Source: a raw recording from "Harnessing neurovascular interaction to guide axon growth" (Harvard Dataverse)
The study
The authors grow small vessels from human brain endothelial cells (hCMEC/D3, unlabelled) and GFP-labelled human brain pericytes in a collagen/hyaluronan hydrogel inside a microfluidic device, for use in spinal cord repair. One part tests the vessels' barrier function. No neurons or axons are described in this assay.

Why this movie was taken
It is one of many stage positions recorded for the barrier assay. 4-kDa FITC-dextran is perfused through the gel, outside the vessels, with or without thrombin, a barrier-disrupting control. The file name gives a high-hyaluronan gel, static culture (read as grown without flow), and no thrombin. Cells and dye are inferred from the paper, as is day 5 of culture; pump rate and perfusion onset are unrecorded. Grey is 488 nm fluorescence: GFP and dextran share this channel, GFP cells as bright shapes and dextran as diffuse signal; regions with less dye look darker. Single confocal plane, 39 frames, 92.6 s apart, 0 to 58.7 min from frame 1; 0.82 µm/pixel. Smoothed, shrunk, fixed contrast, gamma 0.7, not registered, so gel or focus drift can move cells or take them out of plane. Not every field need contain a lumen; fields may overlap.

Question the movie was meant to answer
How does dextran signal inside any vessel lumens compare with the surrounding gel over time?

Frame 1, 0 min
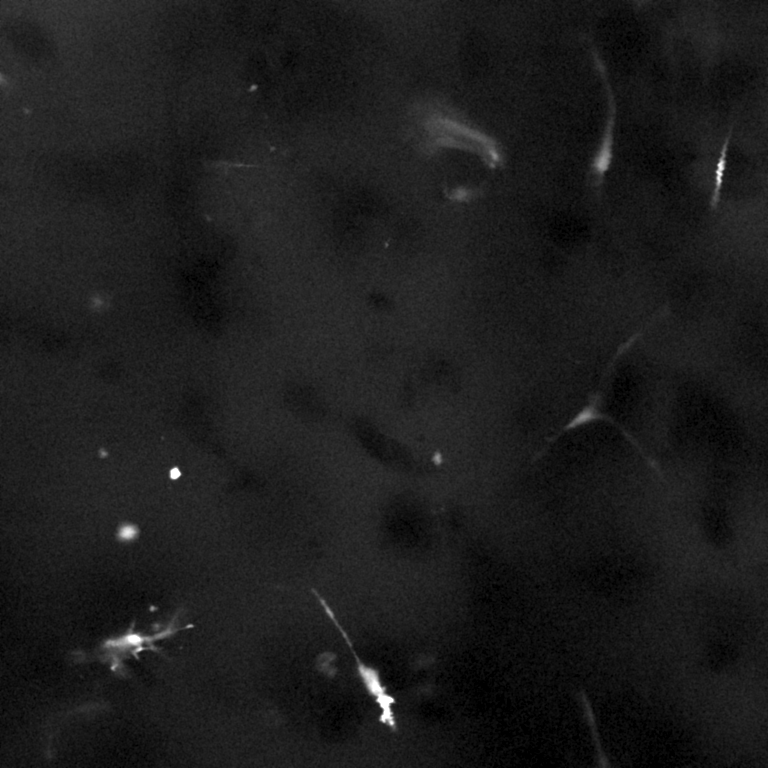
Human brain endothelial cells, unlabelled here, assemble into small tubes in a collagen/hyaluronan gel, while GFP-labelled pericytes spread through the matrix and can settle against the tubes. In brain capillaries, tight junctions between endothelial cells limit paracellular leak, and pericytes help maintain that seal. This assay tests the seal from outside in: 4-kDa dextran, small enough to diffuse readily through a hydrated gel, is supplied around the vessels, so a tight wall should keep a lumen dimmer than the gel, and a leaky one should let it fill. Without thrombin, this field reports baseline barrier function.

At this moment the gel gives only a weak, uneven signal, so dextran is probably scarce, though autofluorescence could contribute. The pericytes are well spread: one extends three slender processes, one a long straight process from a ragged, bright body, and another many short branches. One curved GFP-positive cell partly encircles a round dim space, as a pericyte wrapping a vessel might, but a single plane cannot confirm this. Compact bright bodies may be rounded or dying cells, or fragments. Several dim patches, including an elongated one, could be lumens, unlabelled endothelial cells or out-of-focus structures; dye entering the gel should make any real exclusion clearer.

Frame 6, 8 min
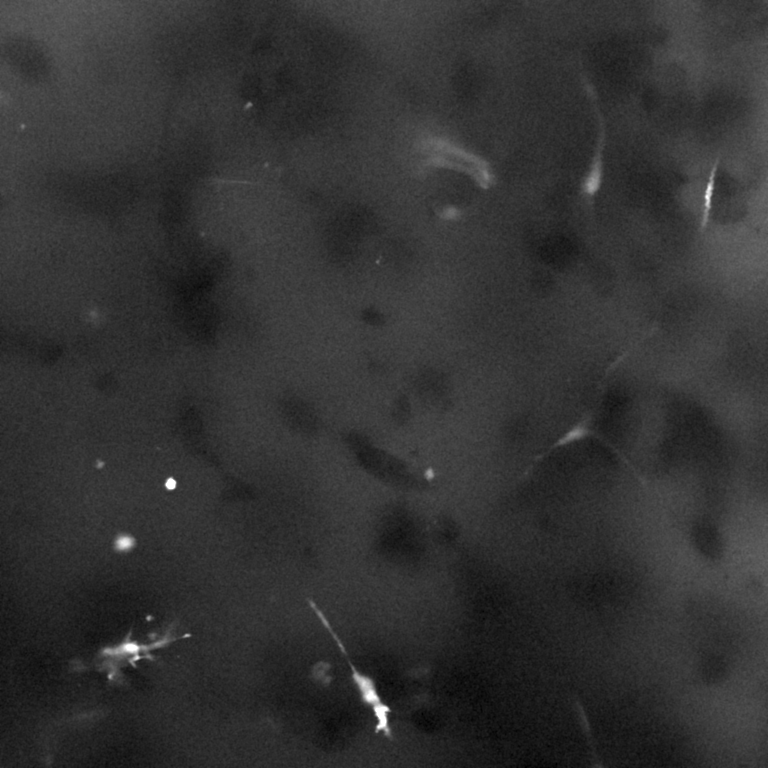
Dextran is now entering the gel: diffuse signal rises across the field, faster after about 5 min and most strongly beside the spindle-shaped pericyte at one edge. Fixed autofluorescence would not readily explain this climb. The uneven rise suggests supply mainly from that side, with diffusion and perhaps slow perfusion carrying dye inward.

The dim patches brighten less than the gel, so their outlines sharpen, especially the elongated one and several rounded ones. They therefore hold less dye, as sealed lumens would, but unlabelled endothelial cell bodies or clusters would exclude dextran too. The space beside the curved pericyte is only slightly dimmer than the gel, so its identity as a lumen remains unsupported.

The pericytes keep their shapes and shift together, farther near the curved cell than near the ragged one. That pattern fits a gel deforming slightly, perhaps under flow or swelling, rather than migration. The three-process cell's fading is probably focus drift and rising background.

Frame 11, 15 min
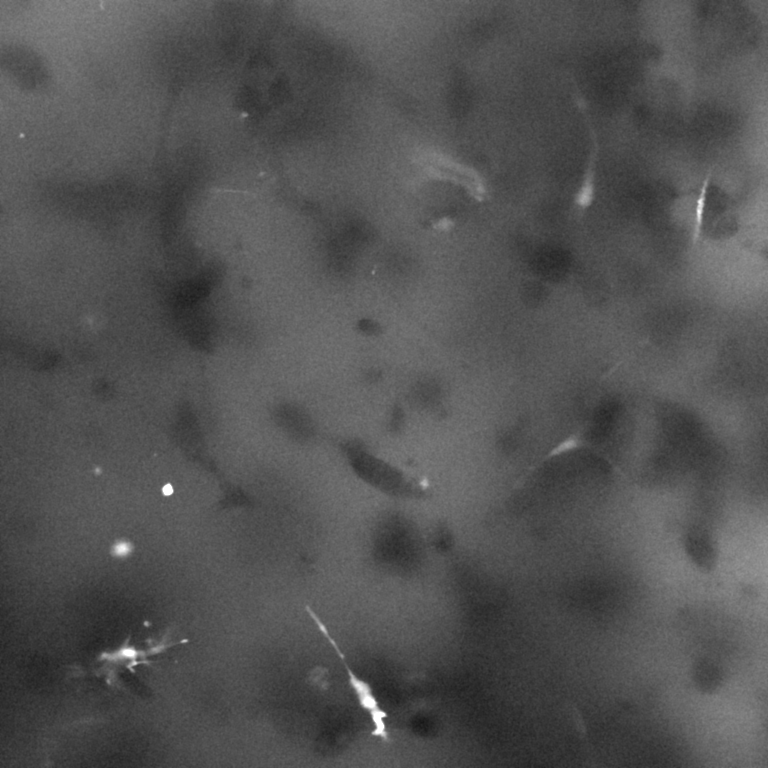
Dextran keeps accumulating in the gel, steadily and without a visible plateau, so supply still exceeds loss. The signal is now high near the upper-left corner and through the centre as well as beside the spindle-shaped pericyte, so my earlier emphasis on supply from one side was too simple. The area around the straight and ragged pericytes still lags.

The added dye outlines unlabelled structures more clearly. The elongated one tapers at its ends and appears joined by a faint strand to a rounded neighbour, while a thin dark strand links another dim patch to a triangular body. These shapes suggest endothelial cells extending processes and joining into cords, which probably precede or connect tubes. They stay dimmer than the gel, but cytoplasm would exclude dextran too, and no separate wall and lumen can be resolved, so this is not yet evidence of a barrier.

The pericytes continue their uneven shared shift, supporting gel deformation; the three-process cell's upper branch fades further, probably leaving focus.

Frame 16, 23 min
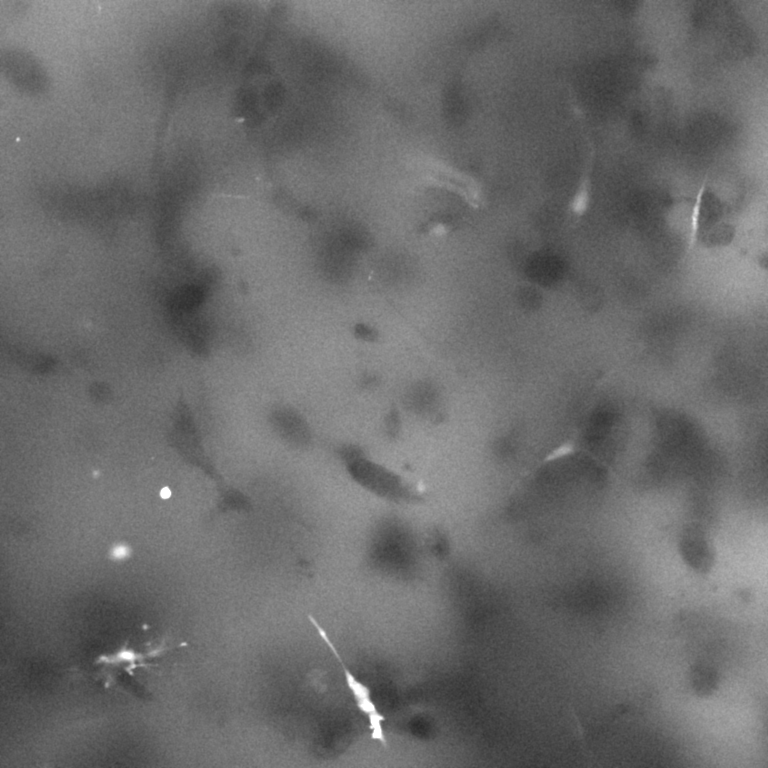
Dextran is still accumulating without an obvious plateau, and the gel between the straight and ragged pericytes is catching up, leaving darker pockets around their bodies. The smoother spread fits diffusion filling in areas that lagged earlier.

The straight pericyte has begun to draw in its thin process, which shortens from about 68 to 57 µm while nearby cells keep their spacing. Its tip withdraws about 6 µm toward the body, and the bright body spreads about 5 µm outward along the process base. This is probably local contraction, with cytoplasm gathering at the base, although a change of focus could contribute. The other pericytes mostly keep their forms and continue the shared shift.

The denser dye now resolves more unlabelled cells. A spindle-shaped cell clearly joins the triangular body through a narrow bridge, and a long curved strand leads into a dark lobed mass that appears to continue faintly toward this pair, supporting the cord interpretation. Several rounded bodies sit against the spindle-shaped pericyte, and the three-process pericyte arches along the sharp upper edge of a broad dim region. These are probably pericytes touching endothelial cells; the dim region is a candidate vessel, though its lower edge is blurred and no wall is visible.

The dim structures brighten too, but stay below the gel. Out-of-focus dextran above and below could add this signal, so it does not by itself indicate leak.

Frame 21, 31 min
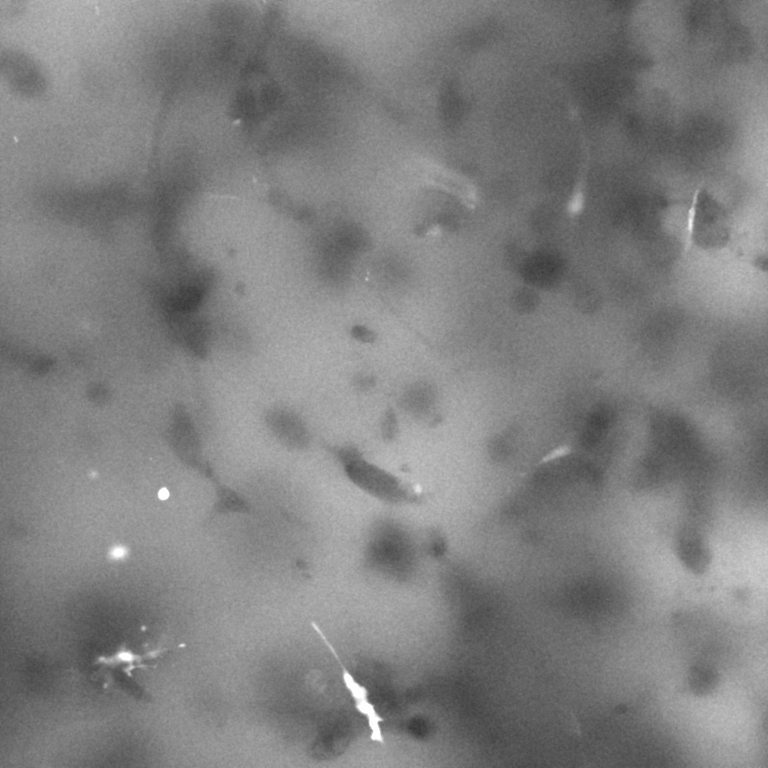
Dextran is still loading the gel, slightly more slowly than before but without a plateau. The unlabelled structures brighten too but stay below the gel: the elongated cell and the spindle-triangle pair remain clearly outlined, so their exclusion persists. That fits intact membranes as well as sealed tubes, and no lumen with a distinguishable wall has appeared.

The straight pericyte keeps drawing in its thin process, from about 57 to 49 µm, while neighbouring cells barely move. The small swelling along the process holds its place in the gel as the tip approaches, then fades by about 29 min. The process therefore shortens from its end inward, rather than sliding or tilting as a whole. Pericytes are contractile (PMC8417582), so this is probably actomyosin-driven retraction after the tip loosened its grip on the matrix, though a tip leaving the plane could shorten it similarly.

The three-process pericyte's arching right branch fades, and the rounded bodies beside the spindle-shaped pericyte blur together, most likely focus drift. The candidate vessel below the arch is therefore no better supported.

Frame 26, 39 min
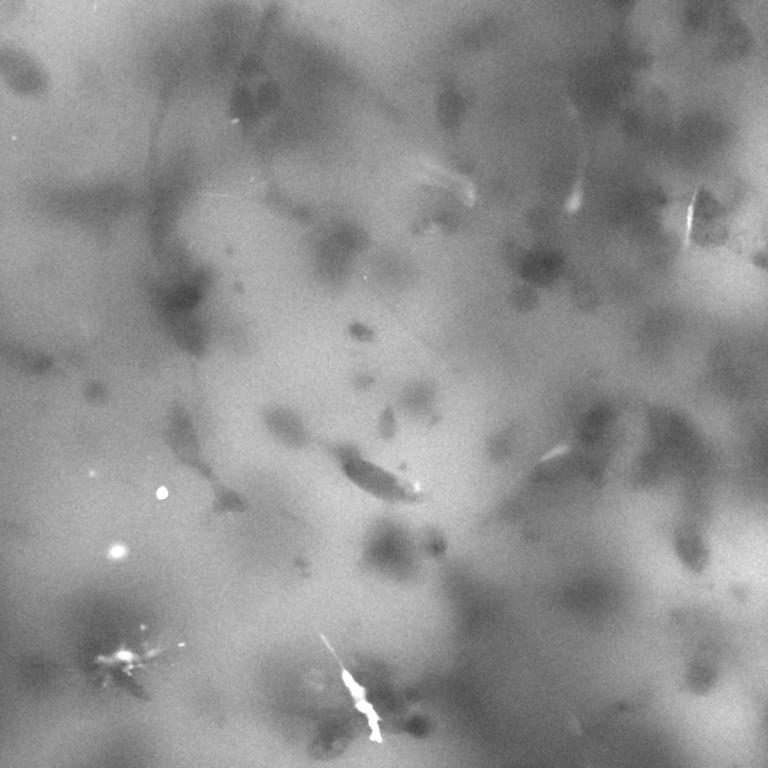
The straight pericyte keeps withdrawing its thin process, which loses about another quarter of its length as the tip moves steadily toward the body while the body and neighbouring cells drift slightly the other way. A gradual shortening, without an abrupt snap, fits continued actomyosin pulling or process disassembly with slowly yielding adhesions. The tip also dims, however, so tilting out of focus could still account for part of it. The ragged pericyte shows no comparable retraction, so this looks local rather than a response of all pericytes to dye or flow.

Dextran still accumulates, most noticeably through the central gel, without a clear plateau. The elongated cell and the spindle-triangle pair remain dimmer than their surroundings, so exclusion has lasted, but they still look like cell bodies or cords rather than walled lumens. Near the upper-left edge, a dim structure sharpens into rounded lobes, probably clustered endothelial cells entering focus, while the curved pericyte's lower bright part and the arching pericyte fade. Neither candidate vessel gains support.

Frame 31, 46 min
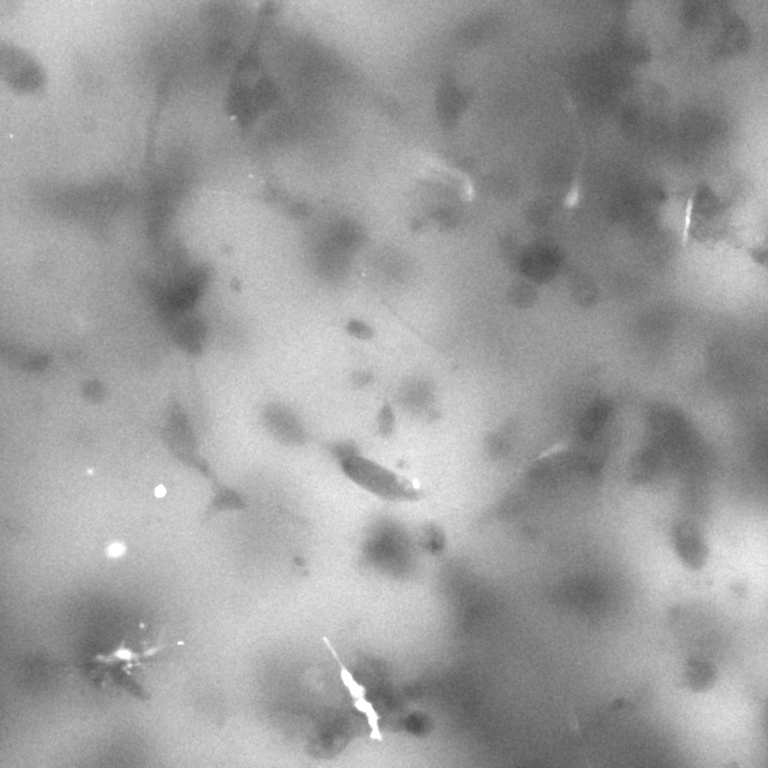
The straight pericyte finishes drawing in its thin process: it loses a further 5 µm by about 42 min, leaving roughly 30 µm, and then holds that length to 46 min. The tip looks brighter and better defined than at its dimmest, which weakens my earlier suggestion that defocus caused much of the shortening. Retraction, probably by actomyosin pulling as adhesions release, fits better, and the halt suggests that the remaining adhesions now balance the pull. The ragged pericyte keeps its long branch and tip, so the response remains local among the cells in view; one of its shorter branches has faded, probably out of focus.

Dextran continues to load the central gel, but the gain beside the spindle-shaped pericyte is becoming small. Supply and loss are probably nearing balance there first. The elongated cell and the spindle-triangle pair stay dimmer, so they still exclude dye, but no wall separates from a lumen and barrier function cannot be judged from them.

Near the upper-left edge, the lobed group sharpens further and shows a tapering extension. These are probably unlabelled endothelial cells coming into focus.

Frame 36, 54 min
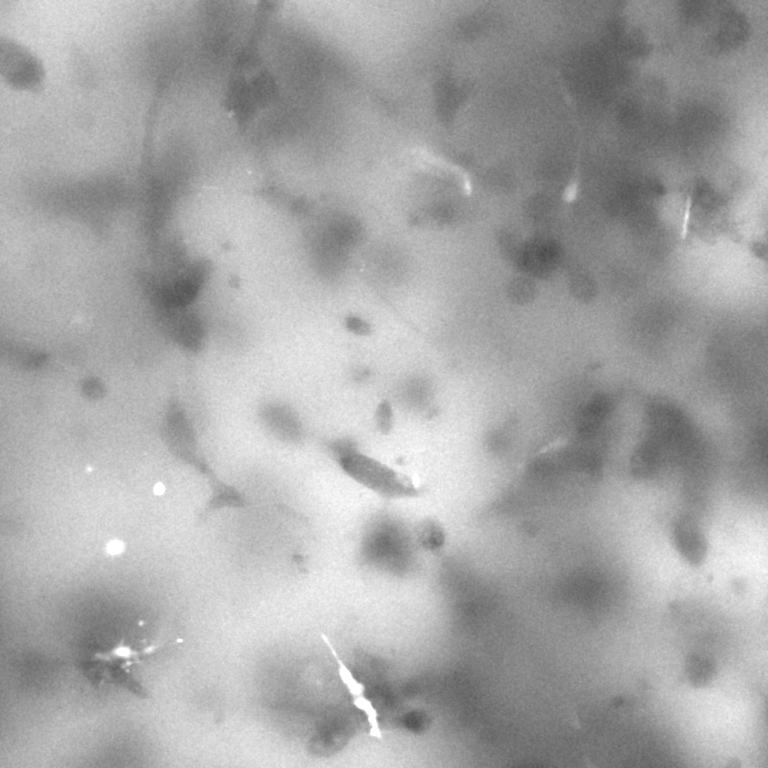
The straight pericyte holds its shortened process: the tip moves with the neighbouring cells' slight drift, and the length stays near 30 µm. This continues the balance between remaining adhesions and actomyosin pull proposed earlier, although a pause cannot be told from an end to the retraction. The ragged pericyte still keeps its long branch and tip.

Dextran continues to build up in the central gel, where supply still exceeds loss, but the gel beside the spindle-shaped pericyte has almost stopped gaining. That early-loading region has probably approached a local balance, while regions filled later are still catching up. The elongated cell and the spindle-triangle pair stay dimmer, showing lasting exclusion but no wall around a lumen.

The faint strand beyond the triangular body persists beside a broad, slightly dim area. It could be a fine endothelial process or the edge of a cell just out of plane. The group near the upper-left edge keeps its lobes and tapering extension, which favours clustered cells in focus over a shape change. The curved pericyte's arc looks more continuous as its lower bright part disappears, probably also from focus, but the space beneath it remains unproven as a vessel.

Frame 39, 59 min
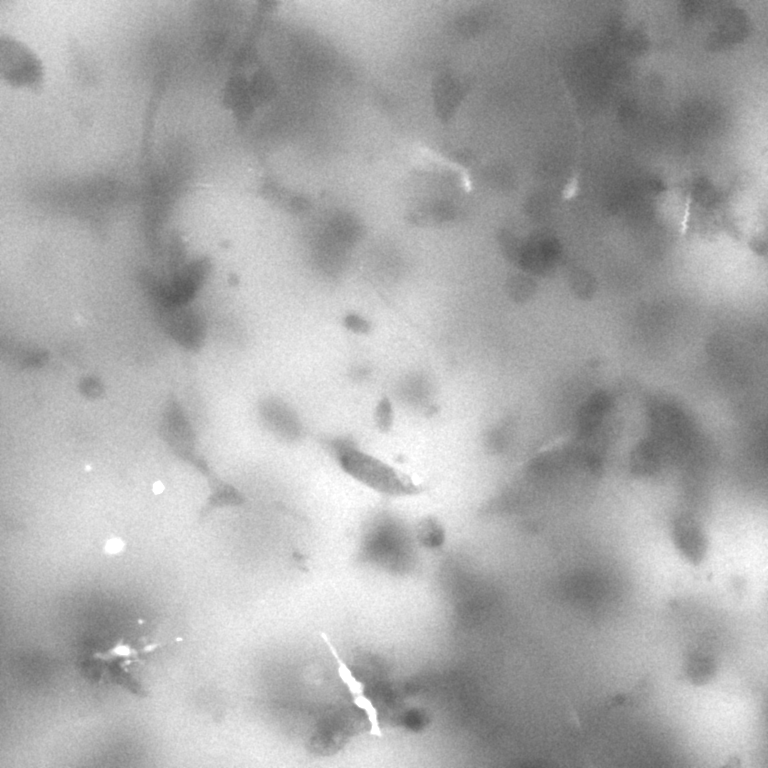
The straight pericyte holds its shortened process: its tip and body move together with the neighbouring cells' slight drift. The halt therefore lasts to the end of the recording, as expected if the remaining adhesions balance contractile pull, although the movie cannot show whether retraction would resume. The ragged pericyte keeps its long branch and tip.

Dextran still rises a little in the central gel, by about 3% since 54 min and at roughly half its fastest rate, while the gel beside the spindle-shaped pericyte no longer gains. Loading is therefore approaching balance unevenly, with the centre not yet level. The elongated cell and the spindle-triangle pair remain dimmer, and their bridges persist. The faint strand beyond the triangular body also stays in place, favouring a fine endothelial process or cell edge over noise.

After nearly an hour, persistent exclusion shows that these structures resist dye entry, but intact cell membranes could explain it as readily as endothelial junctions. Without a resolved lumen, this field cannot provide the lumen-to-gel comparison or establish vessel barrier function.

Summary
Brain endothelial cells can form tubes whose junctions limit paracellular leak, and pericytes can support that seal. Here, 4-kDa dextran supplied outside the cells tests it. From 0 to 15 min dextran spread unevenly through the gel, outlining unlabelled bodies, probably endothelial cells and cords. It then filled lagging regions at a slowing pace: gel beside the spindle-shaped pericyte was nearly level by about 50 min, while the centre was still rising slowly at 59 min. The elongated cell and the spindle-triangle pair stayed dimmer throughout. They brightened nearly in proportion to the gel, the elongated cell's core staying near half the local gel signal, as dye above and below the plane would produce.

Most pericytes kept their general form, with some branches fading as focus changed. The straight pericyte withdrew its thin process between about 15 and 42 min, fastest after 31 min, then held it to 59 min. The cells also shifted together until about 31 min and partly back afterwards, by unequal amounts, which suggests gel deformation, perhaps with stage drift, rather than migration.

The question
Not clearly answered. The frames from 15 to 59 min show unlabelled structures that stay dimmer than the gel while dextran accumulates around them, so dye exclusion itself is well supported. However, no lumen with a distinct wall is resolved, and intact endothelial cell bodies would exclude dextran just as sealed vessels would. The spaces beside the curved pericyte and below the arching one remain unproven candidates. In another field of the same series (field 11), a thin dark rim does separate from an interior at about 0.8 of the gel signal, so wall-like rims can be resolved in this gel; whether that one is a vessel lumen or a vacuolated cell is uncertain. Brightening inside dim structures cannot be read as leak, because out-of-focus dye and GFP share the channel. This field gives a gel-loading record, but no valid lumen-to-gel ratio and no verdict on barrier function.

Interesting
1. The straight pericyte's thin process shortens from about 73 to 30 µm, then stops. The tip withdraws about 30 µm through the gel and the bright body spreads about 10 µm along the base, while a swelling between them keeps its place until it fades. This could be local contractile retraction. A pericyte in field 11 also loses a beaded process end, so the behaviour may not be unique to this cell. I am fairly confident of the shortening, less so of the mechanism; z-stacks, an actin reporter and a myosin inhibitor would test it, with dye-free controls for any effect of perfusion.

2. The shared shift is larger near the curved pericyte (about 35 µm by 31 min) than near the ragged one (about 15 µm), and later partly reverses. Uneven displacement suggests the soft gel strains or turns and then relaxes, perhaps under perfusion. Confidence is moderate for deformation, low for its cause; embedded beads and flow on/off steps would map it.

3. The ragged pericyte lies over a dim, tapering body that becomes visible as dye accumulates, from about 15 min, and a second dim lobe shows where one of its short branches fades later. This could be pericyte–endothelial contact, or a weakly labelled part of the same cell. Confidence is low; endothelial and basement-membrane staining in z-stacks would distinguish these.

